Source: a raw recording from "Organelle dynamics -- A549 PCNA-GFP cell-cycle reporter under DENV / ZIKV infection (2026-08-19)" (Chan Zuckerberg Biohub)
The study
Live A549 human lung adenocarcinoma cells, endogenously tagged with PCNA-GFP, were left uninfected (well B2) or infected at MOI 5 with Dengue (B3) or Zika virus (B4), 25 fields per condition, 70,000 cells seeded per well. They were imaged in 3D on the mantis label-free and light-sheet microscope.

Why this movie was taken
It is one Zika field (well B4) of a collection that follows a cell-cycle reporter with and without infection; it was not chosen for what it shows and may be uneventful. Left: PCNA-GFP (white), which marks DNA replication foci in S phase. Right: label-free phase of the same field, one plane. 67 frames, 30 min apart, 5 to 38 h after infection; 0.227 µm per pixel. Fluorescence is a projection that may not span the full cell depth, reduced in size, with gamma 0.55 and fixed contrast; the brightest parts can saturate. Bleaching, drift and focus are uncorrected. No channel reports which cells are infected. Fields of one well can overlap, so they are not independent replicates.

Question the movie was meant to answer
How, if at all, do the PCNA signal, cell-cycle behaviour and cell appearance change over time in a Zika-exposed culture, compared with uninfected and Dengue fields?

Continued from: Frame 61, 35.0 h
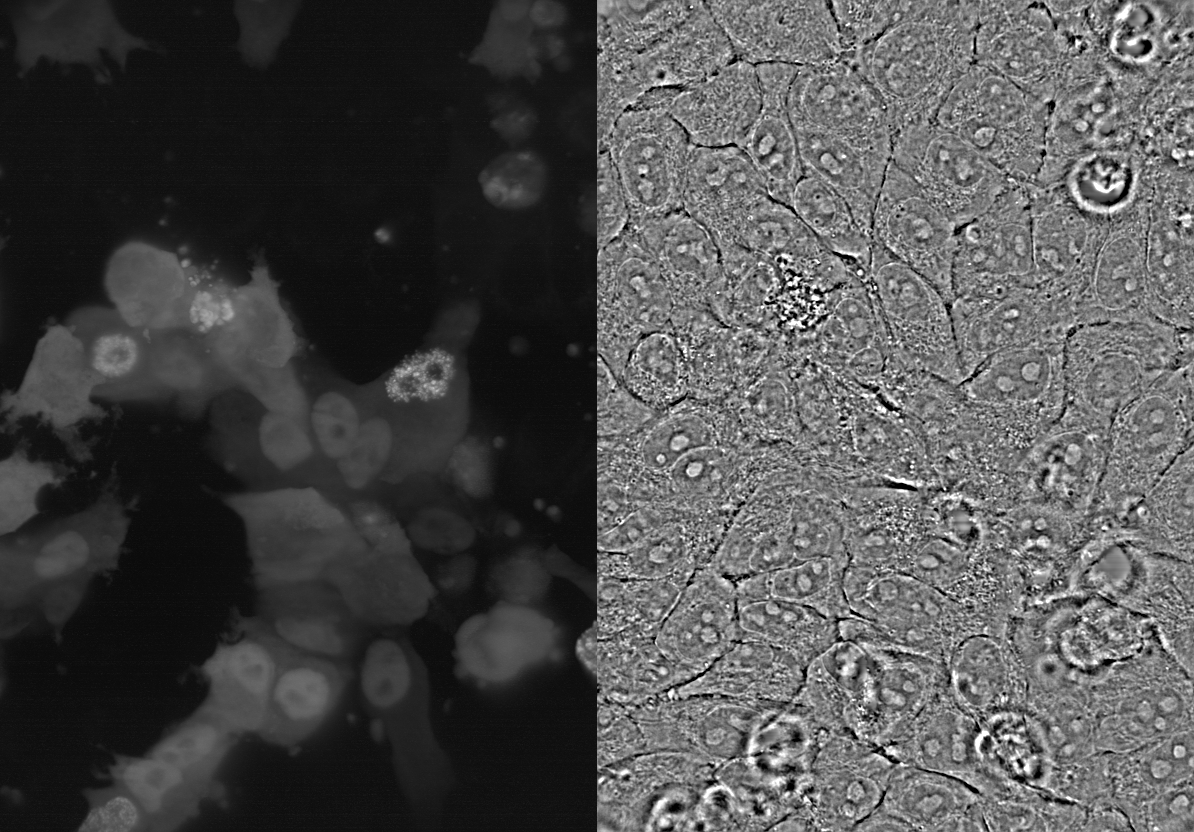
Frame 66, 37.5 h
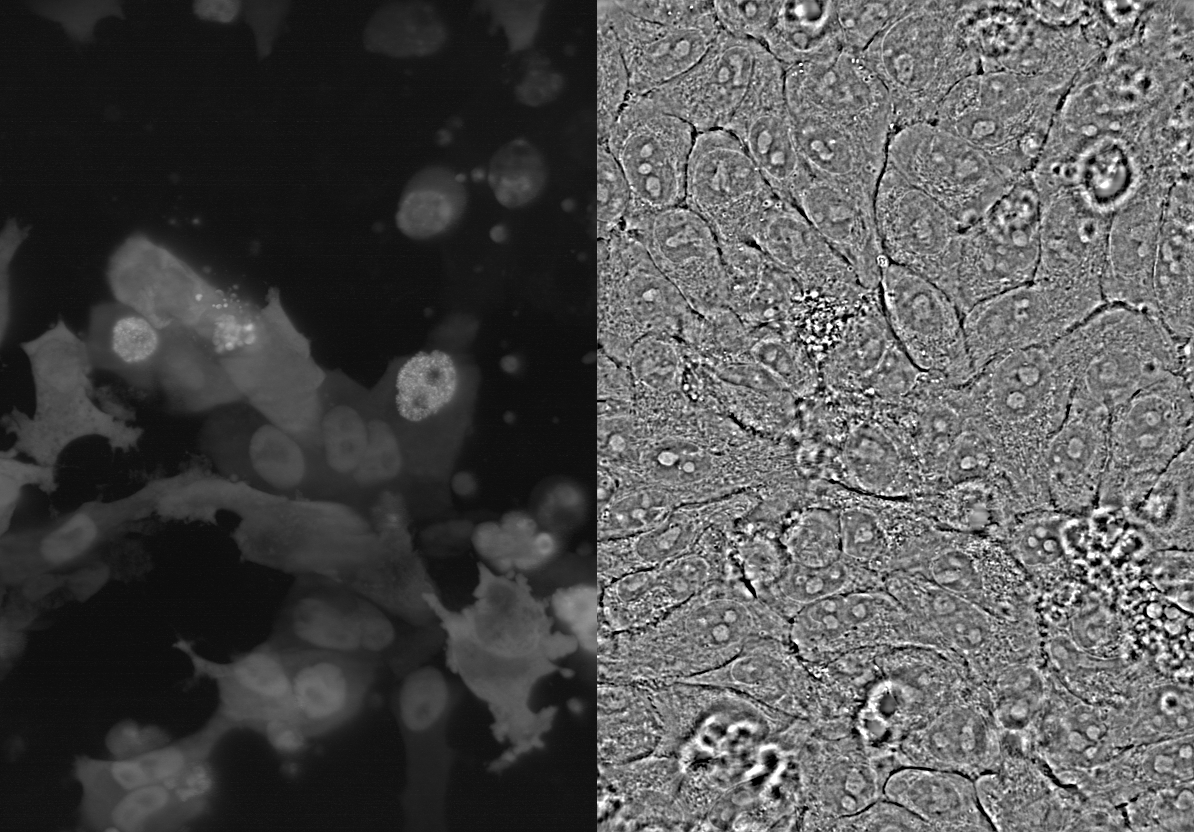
Division, replication and death continue side by side at 37.5 h. The round, blebbing lower-right cell is exiting mitosis: at 35.5 h it opens into two adjoining parts and by 36.0 h it has spread. It finished S by 31.0 h, so its G2 lasted about 3.5 to 4 h. A dim nuclear outline returns by 37.5 h, but the parts are no longer clearly separate, so overlap or failed cytokinesis is possible. A weakly tagged cell left of centre rounds at 37.0 h and appears paired by 37.5 h, probably another division.

The two recent S-phase entrants keep replicating. The right-of-centre nucleus becomes rounder and larger, filled with fine foci. The irregular nucleus's daughters still lack distinct PCNA-bright nuclei 6.5 h after division, suggesting persistent failure to concentrate PCNA there.

Just above the dividing lower-right cell, PCNA-bright refractile globules appear at 36.0 h near the vacuolated body. Either that already dying cell has finally fragmented, or remains from beyond the edge have drifted in, so this need not be a new death. Dead or detached bodies also accumulate at the right. Zika cytopathic effect remains plausible, but this field alone cannot establish it.

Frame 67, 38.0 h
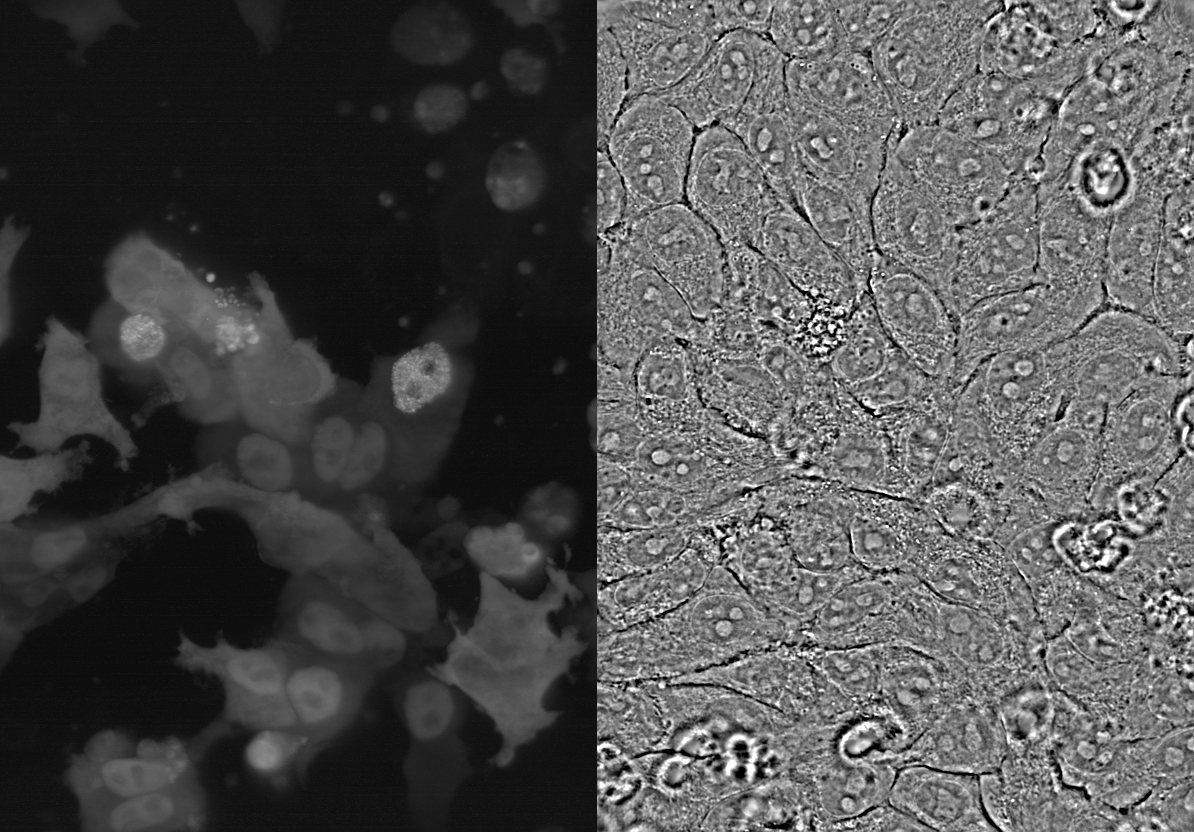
The layer keeps replicating its DNA through this last interval, with no new mitosis or clear new death. Both recent S-phase entrants retain fine PCNA foci; the right-of-centre nucleus is still in an early to mid S pattern about 4 h after starting. The lower-right cell spreads further and a faint line again separates its two parts, favouring overlapping daughters over failed cytokinesis, although neither nucleus concentrates PCNA yet. The irregular nucleus's daughters also remain diffuse.

Several dead bodies are loose. The granular one at the upper right has left its place, probably drifting upward, and exposes intact cells; the right-edge body is gone too. Some bodies counted earlier may therefore have died elsewhere. Near the bottom, a refractile body becomes rounder and PCNA-brighter, either condensing or shifting.

Across 33 h, PCNA loading, unloading and division continued while apparent death rose late. That argues against a field-wide block, but not against Zika effects in individual cells.

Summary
PCNA clamps load where DNA is copied, so tagged nuclei fill with fine foci in S phase, coarsen to large clusters late, and turn smooth when clamps unload. PCNA fills the cell once the nuclear envelope breaks down at mitosis. This asynchronous A549 layer went through that sequence repeatedly. At 6.5 h two touching nuclei entered S together while a G2 cell divided. Followed cells spent about 1 to 3 h in G2 early on; two late ones took about 3.5 to 5 h. The touching nuclei shared one cell: one finished S at 16.5 h, the other near 22 h, and both entered mitosis together by 23.5 h, probably dividing into three. An irregular nucleus replicated from 12 to 25.5 h and divided by 31 h. The first convincing death came at 13.5 h. At 25 h that cell's probable sister and a daughter with a folded nucleus died too; from 31.5 h deaths spread and included two cells in S phase. New S-phase entries at 32 and 34 h and divisions up to 37.5 h show the cycle still turning, although only two clearly focal nuclei remained at 38 h, against about a dozen at 5 h.

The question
Partly. In this field, focal nuclei fall from about 13 at 5 h to 7 at 17.5 h, 4 at 27.5 h and 2 at 38 h, and refractile, dead-looking material rises from about 1 to 2% of the phase area before 25 h to 6.6% at 38 h. A second Zika field does the same (7.6% at 38 h), and one Dengue field rises earlier, from about 24 h, to 7.8 to 10%. Three uninfected fields stay at 0.2 to 1.7% at 38 h. Late death is therefore stronger in the exposed wells sampled, consistent with virus cytopathic effect. Apoptosis is reported in A549 cells 48 h after high-MOI Zika infection, while low-dose infection spared wild-type A549 for 6 days (PMC7349056). The S-phase decline is less certain: replication falls in both Zika fields and the Dengue field, while uninfected fields show no shared trend. There is one well per condition, tagged cells differ in number, and the uninfected field examined in phase is sparser, so crowding is unmatched. S-phase entry at 32 to 34 h and division at 35.5 to 37.5 h argue against a field-wide block. Infection is unmarked, so no individual cell's fate can be attributed to Zika.

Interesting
1. Two nuclei in one cell began S together but finished about 5.5 h apart, and mitosis waited for the slower one. Unfinished replication may restrain the shared cytoplasm's entry into mitosis. Binucleation is likely; the mechanism is a guess. Test: follow many binucleate cells with a membrane marker and inhibit ATR or CHK1.

2. The irregular nucleus's daughters still lacked PCNA-bright nuclei about 7 h after division, and daughters born at 15 h were also diffuse for at least 5 h. One uninfected pair regained nuclear PCNA within about 1 to 3 h. Nuclear reassembly or import may fail, from chromosome errors, stress or virus. An interphase cell here also leaked PCNA into its cytoplasm at 7 to 8 h, so the nuclear envelope itself may be fragile. The causes are unknown. Test: add lamin and import reporters, stain for Zika envelope protein, and compare many daughters in mock wells.

3. Bright PCNA globules beside the binucleate cell's progeny persisted from 25 to 38 h, over dark granular material in phase. They could be a fragmented third daughter, engulfed apoptotic debris (fragments had drifted beside this cell an hour earlier) or aggregates; I cannot choose confidently. Test: inspect the full 3D stack, then label DNA, LAMP1 and cleaved caspase-3.

